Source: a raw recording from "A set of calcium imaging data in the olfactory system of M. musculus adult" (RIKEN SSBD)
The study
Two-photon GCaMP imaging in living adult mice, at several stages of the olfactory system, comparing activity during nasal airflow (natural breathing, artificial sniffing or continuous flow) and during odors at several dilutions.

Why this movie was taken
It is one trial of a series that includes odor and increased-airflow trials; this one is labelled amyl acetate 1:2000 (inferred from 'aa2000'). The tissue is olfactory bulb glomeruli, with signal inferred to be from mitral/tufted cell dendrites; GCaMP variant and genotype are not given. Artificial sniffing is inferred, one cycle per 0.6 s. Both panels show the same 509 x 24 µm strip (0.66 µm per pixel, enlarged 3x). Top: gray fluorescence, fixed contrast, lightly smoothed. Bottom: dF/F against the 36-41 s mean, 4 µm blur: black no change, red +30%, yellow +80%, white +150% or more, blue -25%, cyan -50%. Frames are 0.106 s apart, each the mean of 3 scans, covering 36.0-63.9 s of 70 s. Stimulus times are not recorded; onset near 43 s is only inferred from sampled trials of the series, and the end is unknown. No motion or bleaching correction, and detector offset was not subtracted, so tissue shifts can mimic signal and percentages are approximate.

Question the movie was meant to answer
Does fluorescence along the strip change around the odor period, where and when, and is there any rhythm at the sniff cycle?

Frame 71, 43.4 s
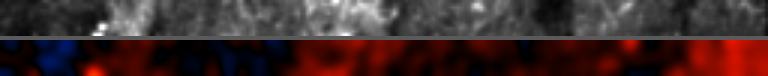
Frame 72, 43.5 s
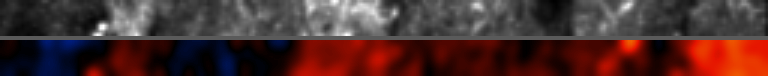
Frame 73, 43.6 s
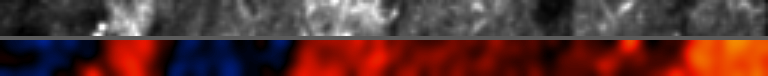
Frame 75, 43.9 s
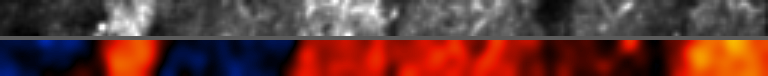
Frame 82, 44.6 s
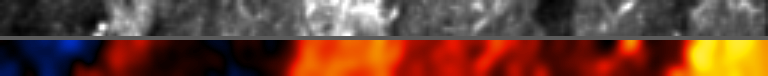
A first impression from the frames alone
Sustained suppression time-locked to the far-end excitation, with a damped sniff rhythm. Seen: this tissue cycles around reference before odor. It falls below reference within about 0.3 s of the far-end recruitment, stays about 6-9% low with sniff swings roughly halved, and returns to reference within about 0.6 s of the far-end collapse. The low is flat while the far-end response falls from about 78% to 32%, so its depth does not follow the excitation. Inference: a graded lateral signal from the far-end tufts should have weakened with them. A flat, on/off low fits reduced sensory drive (odor blocking or inverse agonism at its receptor, or tonic presynaptic inhibition) better, although saturated inhibition, or inhibition from glomeruli outside the strip, could also be flat. By the earlier comparison, increased airflow raised this tissue, so the sign depends on the stimulus. Sharp onset and release argue against bleaching.

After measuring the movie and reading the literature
Odor switches one dim bulb region down
In one trial, while amyl acetate excited most of this strip of mouse olfactory bulb, a dim patch at the near end went dimmer within about one sniff, lost about half of its sniff-by-sniff flicker, stayed low for about 12 seconds and recovered as the odor response ended; the cause is untested.

What is missing comes first: one odor trial, no repeat, no blank, no other dilution, no input imaging and no drug. The event is shown; its cause is not.

A dim patch at the near end flickers once per sniff. When amyl acetate recruits the far-end tufts, the patch goes down. All 19 odor cycles lie below all 12 cycles before and all 12 after: means -0.1±1.0, -5.6±0.6 and +0.1±0.7%. Flicker falls from about 2.7 to 1.2 and recovers. All 7 of 7 bins across the patch show both changes. It is not unique: a bin at column 72 does too, and columns 76 and 216 show one of the two. Against a sniff template the patch departs 0.1-0.2 s after the far end and returns 0.7-1.1 s after the far end starts falling. The percentage is diluted by detector offset.

Artefacts are unlikely. Other tissue brightens in the same frames and recovery is complete. Local in-plane shift, up to 0.5 um, explains about 1% of an 11-15% gray change. Frame averaging cannot halve a 0.6 s rhythm. A slight local axial shift is not formally excluded. A general airflow loss is unlikely, since equally airflow-sensitive tissue nearby falls about a fifth as much.

The first reader argued that a flat low is not graded inhibition from the far end. For the mean, I agree: the far end halves while the low slightly deepens. But the rhythm tells another story. It is most damped early, when excitation peaks, and partly returns, 0.68 to 1.50; tissue at columns 55-95 behaves alike. That favours some inhibition graded with excitation.

The airflow trial raises the same 7 of 7 bins. Between states, mean and rhythm change in similar ratio with opposite signs (1.96 and 2.21), as if one sniff-coupled drive were turned down or up. Within trials this fails: under odor the mean deepens as rhythm returns, and under airflow the mean halves while rhythm holds. A single scaled drive is therefore too simple.

Print is divided. Suppressed tufts nearly always show suppressed glutamate (PMC8059884), yet suppression also grows with excitation (PMC11908152). I put reduced excitatory drive at about 45% and saturated, off-strip or partly graded inhibition at about 40%; receptor block in particular, about 20%, is untested.

Odor-suppressed glomeruli are well known; the nearest paper I opened is PMC8059884. What remains is one patch, in one odor and one airflow trial, with opposite changes. The likely source paper and its laboratory's study of sensory-neuron inhibition could not be read and may already contain it. I score this as a new case of a known kind.

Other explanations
1. Inhibition between glomeruli, saturated or from outside the strip, perhaps with a graded part: about 40%. FOR: rhythm damping is greatest when excitation is greatest, both in the patch (0.68 early, 1.50 late; 2.3-2.8 before) and in columns 55-95 (2.32 early, 4.08 late; 3.8-4.1 before); release comes only when the far end is below about 10%; PMC11908152 reports suppression growing with excitation. AGAINST: the mean low deepens as the far end halves, so inhibition simply proportional to the far end is excluded for the mean; the evidence in PMC8059884.
2. Less airflow during odor: about 5%. AGAINST: columns 55-95 gain 6.8% with airflow (patch 5.8%) but lose only 1.2% with odor (patch 5.5%); rhythm at columns 192-222 is unchanged. FOR: rhythm in columns 55-95 does dip early, and odor excitation or scatter could mask a fall.
3. Tissue shift or focus: about 5%. Local shift fits inside the patch reach 0.24 native pixel (0.5 um), and explain about -0.8% to +1.1% of a -11 to -15% gray change, sign depending on the window. Its pattern keeps a 0.97-0.98 correlation with reference. Shift of columns 55-96 is 0.03 pixel or less, and regressing it out leaves -5.62 versus -5.64. AGAINST excluding it: the patch's template contrast falls to 0.79-0.80 in columns 0-29, which dimming predicts but a slight axial shift could also give.
4. Bleaching, laser or detector drift, display scaling: excluded by recovery and by opposite signs in the same frames.
5. Scatter: neighbours brighten, and the patch rhythm is about 115 degrees from columns 55-95. Part of the residual rhythm during odor could be scatter.

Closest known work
Nearest opened: PMC8059884. Same: odor suppression in mitral/tufted tufts, below baseline, sometimes during artificial inhalation; 7.2% of glomerulus-odor pairs were purely suppressed in glutamate; attributed to lower drive. Left as new: only the pairing in one patch of an odor-locked low with halved sniff rhythm and an opposite change under increased airflow; I did not find that pairing in the passages read.
- PMC11908152 (opened): odor-suppressed mitral/tufted glomeruli, isoamyl acetate among the odors; suppression grows with excitation. Differs: awake; favours inhibition.
- PMC3578271 (opened): a glomerulus and juxtaglomerular cells that decrease during odor; active cells silenced, resuming rapidly at odor end. Differs: cell type and dye.
- PMC6597857 (opened): inhalation-linked suppression, including with clean air. Differs: phasic, slow inhalations.
- PMC13116878 (opened): basal glomerular activity partly driven by airflow, allowing graded decreases.
- PMC7335155 (opened): inhibitory and antagonistic responses in sensory neurons. Differs: mostly mixtures.
- Not opened, known from reference lists and not returned by searches: Inagaki, Iwata, Iwamoto and Imai 2020 (inhibition in sensory neurons in vivo) and Economo 2016 (selective inhibition among glomeruli). Either may cover this.

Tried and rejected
- Inhibition proportional to the far end: rejected for the mean, not for the rhythm.
- My own single-drive reading (mean and rhythm on one line): holds between states, fails within trials; narrowed.
- Uniqueness of the patch: rejected; bins at columns 72, 76 and 216 show parts of it.
- Lateral motion: cannot account for the low. Fits over strongly responding columns were set aside because they absorb response changes.
- Global airflow reduction: unlikely.
- Projection, averaging and excerpting: each frame is a mean of 3 scans over 0.106 s, which lowers a 0.6 s rhythm by about 5% equally at all times (calculation), so it cannot make the halving. The 4 um blur could mix in brightening neighbours, which would hide rather than create a low. The 36-41 s reference sets zero, but levels before 43.2 s and after 56 s agree with it. The movie is a chosen part of a 70 s recording, so slower trends are unseen.
- Positive control: the same fits detect the airflow rise and the far end's gained rhythm, 0.6 to 4.2.

